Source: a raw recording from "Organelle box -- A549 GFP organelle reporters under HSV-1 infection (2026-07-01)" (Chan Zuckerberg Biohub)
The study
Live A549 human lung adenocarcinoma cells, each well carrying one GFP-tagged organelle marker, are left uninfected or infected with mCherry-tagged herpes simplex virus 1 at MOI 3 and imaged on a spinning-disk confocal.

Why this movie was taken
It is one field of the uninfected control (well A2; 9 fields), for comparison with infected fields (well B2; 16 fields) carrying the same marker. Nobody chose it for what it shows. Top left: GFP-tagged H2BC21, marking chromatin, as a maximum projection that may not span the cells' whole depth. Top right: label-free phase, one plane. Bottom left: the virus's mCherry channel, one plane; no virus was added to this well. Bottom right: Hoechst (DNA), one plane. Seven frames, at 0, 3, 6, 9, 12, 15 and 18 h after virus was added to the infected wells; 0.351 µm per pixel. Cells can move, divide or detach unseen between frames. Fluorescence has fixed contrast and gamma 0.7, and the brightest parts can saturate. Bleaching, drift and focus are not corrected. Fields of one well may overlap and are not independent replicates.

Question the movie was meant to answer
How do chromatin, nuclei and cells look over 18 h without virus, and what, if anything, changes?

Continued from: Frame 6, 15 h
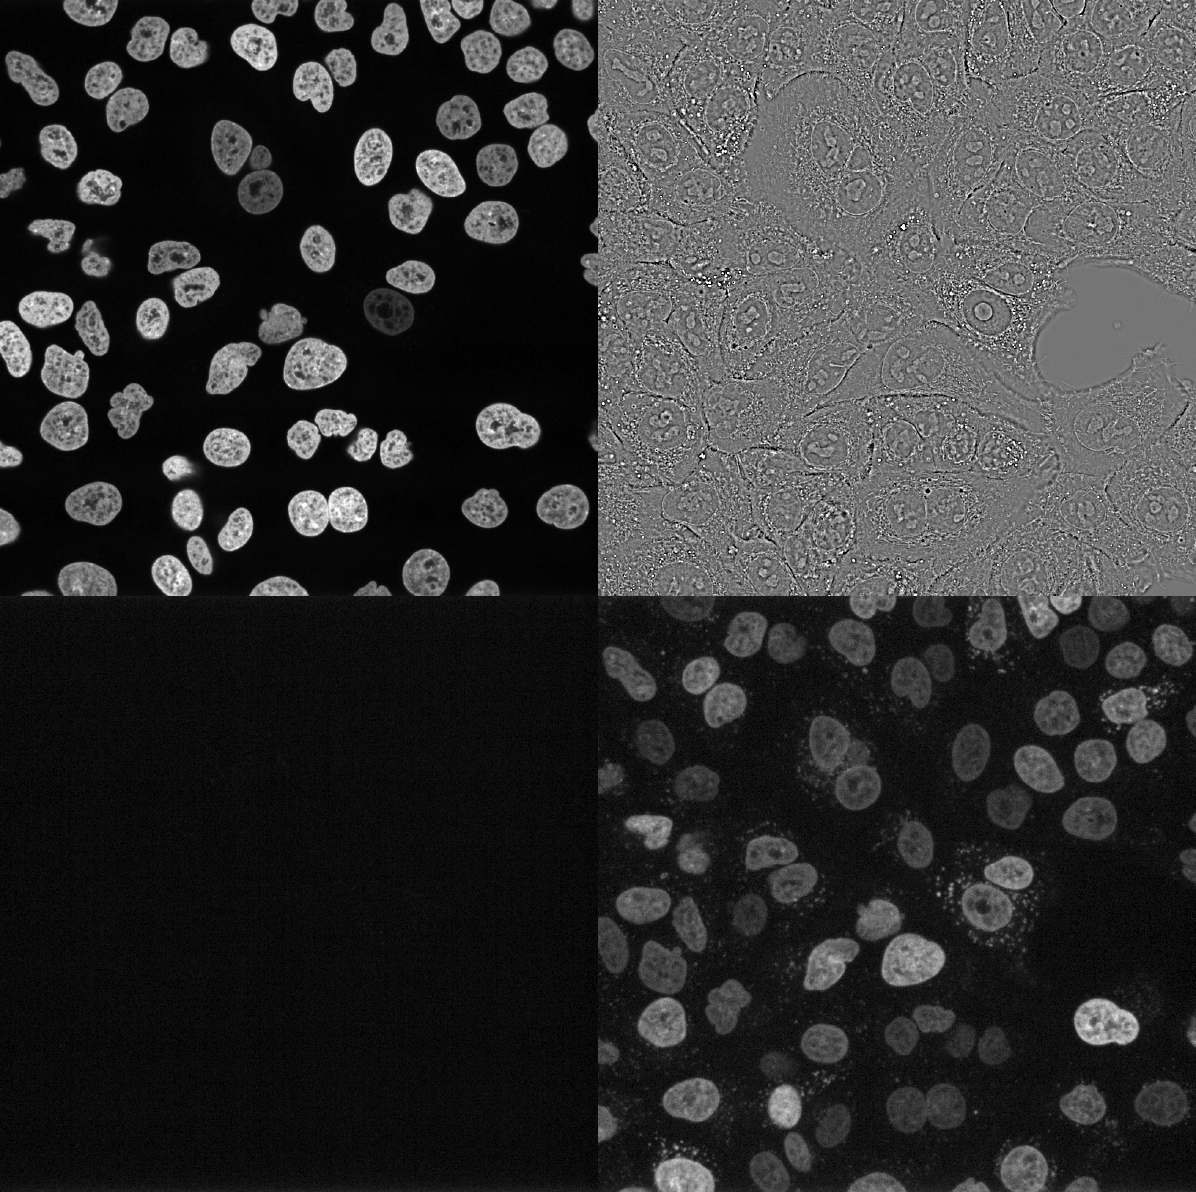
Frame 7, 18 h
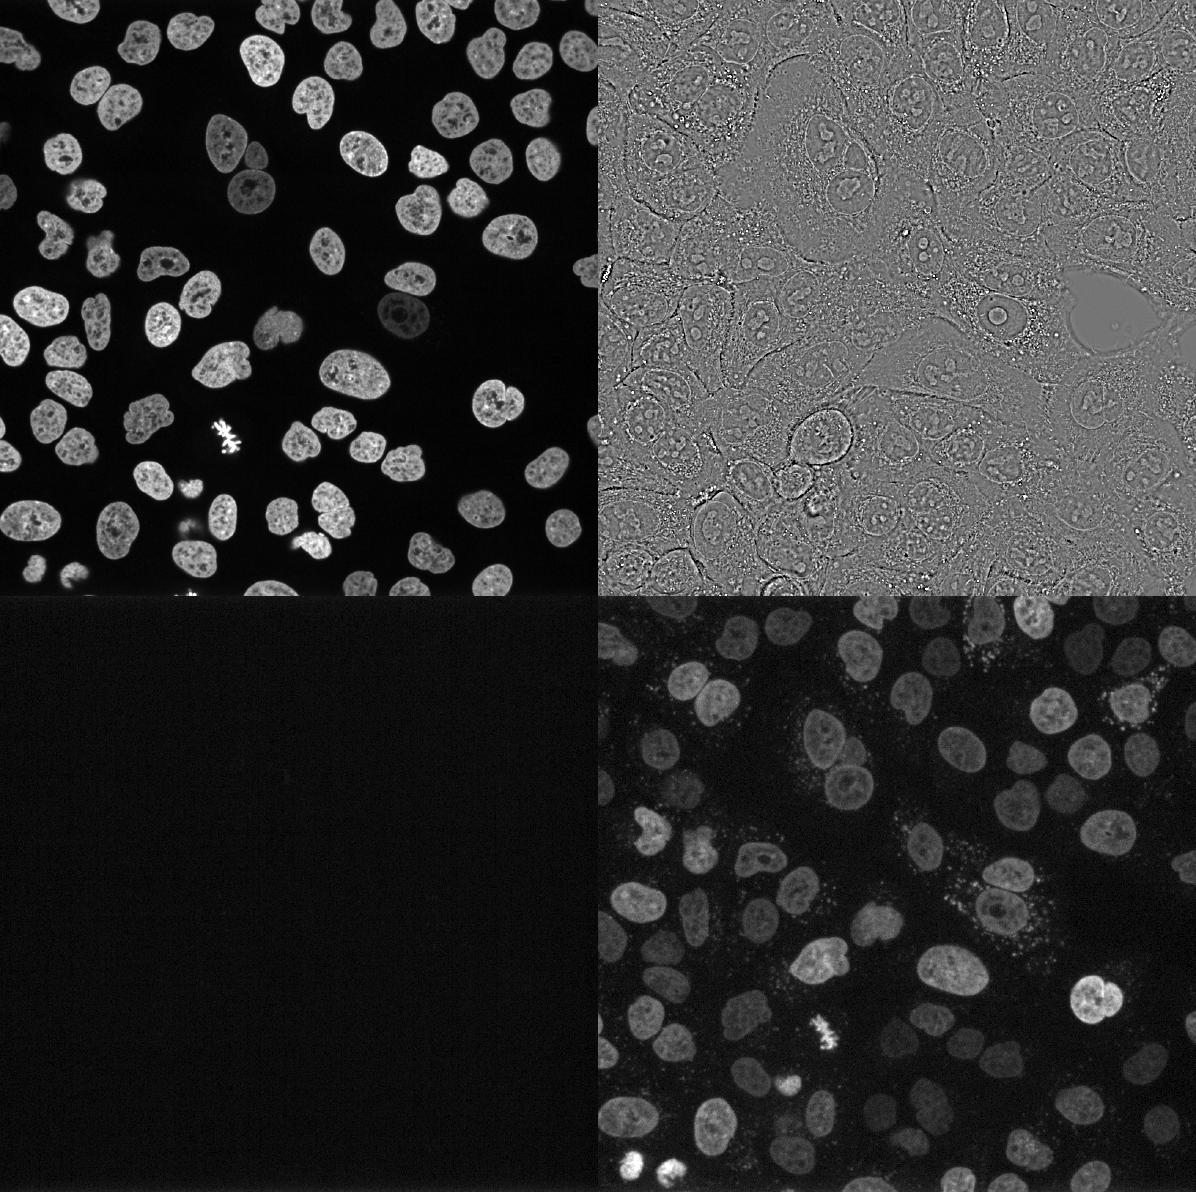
The uninfected sheet is still dividing at the end of the series. A round interphase nucleus in the lower left-centre has been replaced by a ragged plate of condensed chromosomes, bright in both H2B and Hoechst, inside a newly rounded cell, fitting late prometaphase or metaphase. A second rounded cell, cut by the lower margin, also holds bright, condensed H2B clumps and is probably in mitosis.

Several divisions probably finished unseen. Four smaller nuclei replace two large ones at left, and four replace the touching pair near the lower margin. Near the lower-left corner, a large nucleus has given way to two compact, Hoechst-bright ones, probably very young daughters.

One small rounded cell holds compact, Hoechst-bright chromatin beside a granular body; late division or cell death could explain it. The lobed nucleus that looked fragmented is textured and largely continuous, favouring tilt over damage.

Spreading cells have nearly closed the last large gap, while the three-nucleus cell persists. Without virus, interphase chromatin keeps its texture and nucleolar gaps through 18 h, and mCherry stays blank.

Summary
These A549 cells cycle and spread as a cohesive sheet. H2B in their nucleosomes shows chromatin opening around nucleoli in interphase and condensing for division. At 0 h one pair fitted late mitosis and an edge cell was near metaphase; by 3 h interphase nuclei had replaced both. A side-on metaphase plate at 6 h, separated chromosome masses and a clumped rounded cell at 9 h, prophase-like nuclei at 12 h, and at 18 h a late prometaphase or metaphase cell plus a second mitotic-looking cell at the margin show division continuing. Clearly condensed chromosomes were absent at 15 h, and at 3 h only a rounded cell with two faint patches suggested mitosis. Paired smaller nuclei repeatedly replaced large ones, so many mitoses probably finished unseen between frames. Nuclei in the field rose from the mid-50s to the mid-80s, through division plus any net migration. Spreading and crowding shrank open space from about a fifth of the field to a few percent or less by 18 h. A broad three-nucleus cell persisted throughout without visible division. Death was not clearly seen, although one compact, Hoechst-bright cell at 18 h remains ambiguous.

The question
The movie answers this partly. Without virus, interphase chromatin stays textured, with nucleolar gaps and no lasting, field-wide shift to the nuclear edge: the median rim-to-centre H2B ratio stays at 1.0–1.2 (0–18 h), as in two other uninfected fields, whereas in one HSV-1-infected field it reaches about 1.5 at 9 h and 3.8 at 18 h. The main changes are division, denser packing and gap closure; mCherry stays blank. Condensed or clumped chromatin (0, 6, 9, 12 and 18 h), lobed nuclei and transient blur also occur without infection, so none alone identifies virus. Median nuclear Hoechst falls by about 60%. Sharing DNA at division cannot be the only cause, because the weakly H2B-labelled nucleus loses about 70% without visibly dividing; uniform bleaching alone fits poorly too, because one lobed nucleus apparently keeps its signal from 6 to 18 h. Bleaching, dye loss and focus remain unseparated. Three-hour sampling leaves lineages and mitotic timing uncertain, and one field cannot represent the well.

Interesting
1. Nuclei apparently sharing one cytoplasm keep unequal H2B (0–18 h): the larger two differ about twofold at 6–9 h and 1.5-fold at 18 h, but only about 1.3-fold in Hoechst. They may differ in histone loading, import or DNA content, or come from cell fusion. I am moderately sure of the difference, less of shared cytoplasm. Membrane labelling, full z-stacks and H2B FRAP would test this.

2. The weakly H2B-labelled cell keeps one round, conspicuous nucleolus in phase and never visibly divides, while its H2B signal halves. Quiescence, senescence or nucleolar stress are possible, and bleaching or histone turnover could lower the signal. Persistence is clear; cause is a guess. Fibrillarin, nascent rRNA, EdU and p21 staining would help.

3. Cytoplasmic Hoechst specks, strongest around that cell at 0 h, surround several more cells by 15–18 h, when their number in the field has roughly doubled; two other uninfected fields show a similar rise. Dye trapped in lysosomes is plausible; mitochondrial DNA or mycoplasma are alternatives. I am fairly confident of the spread, not the source. LysoTracker, mitochondrial co-labelling, mycoplasma PCR and dye-free controls would distinguish them.

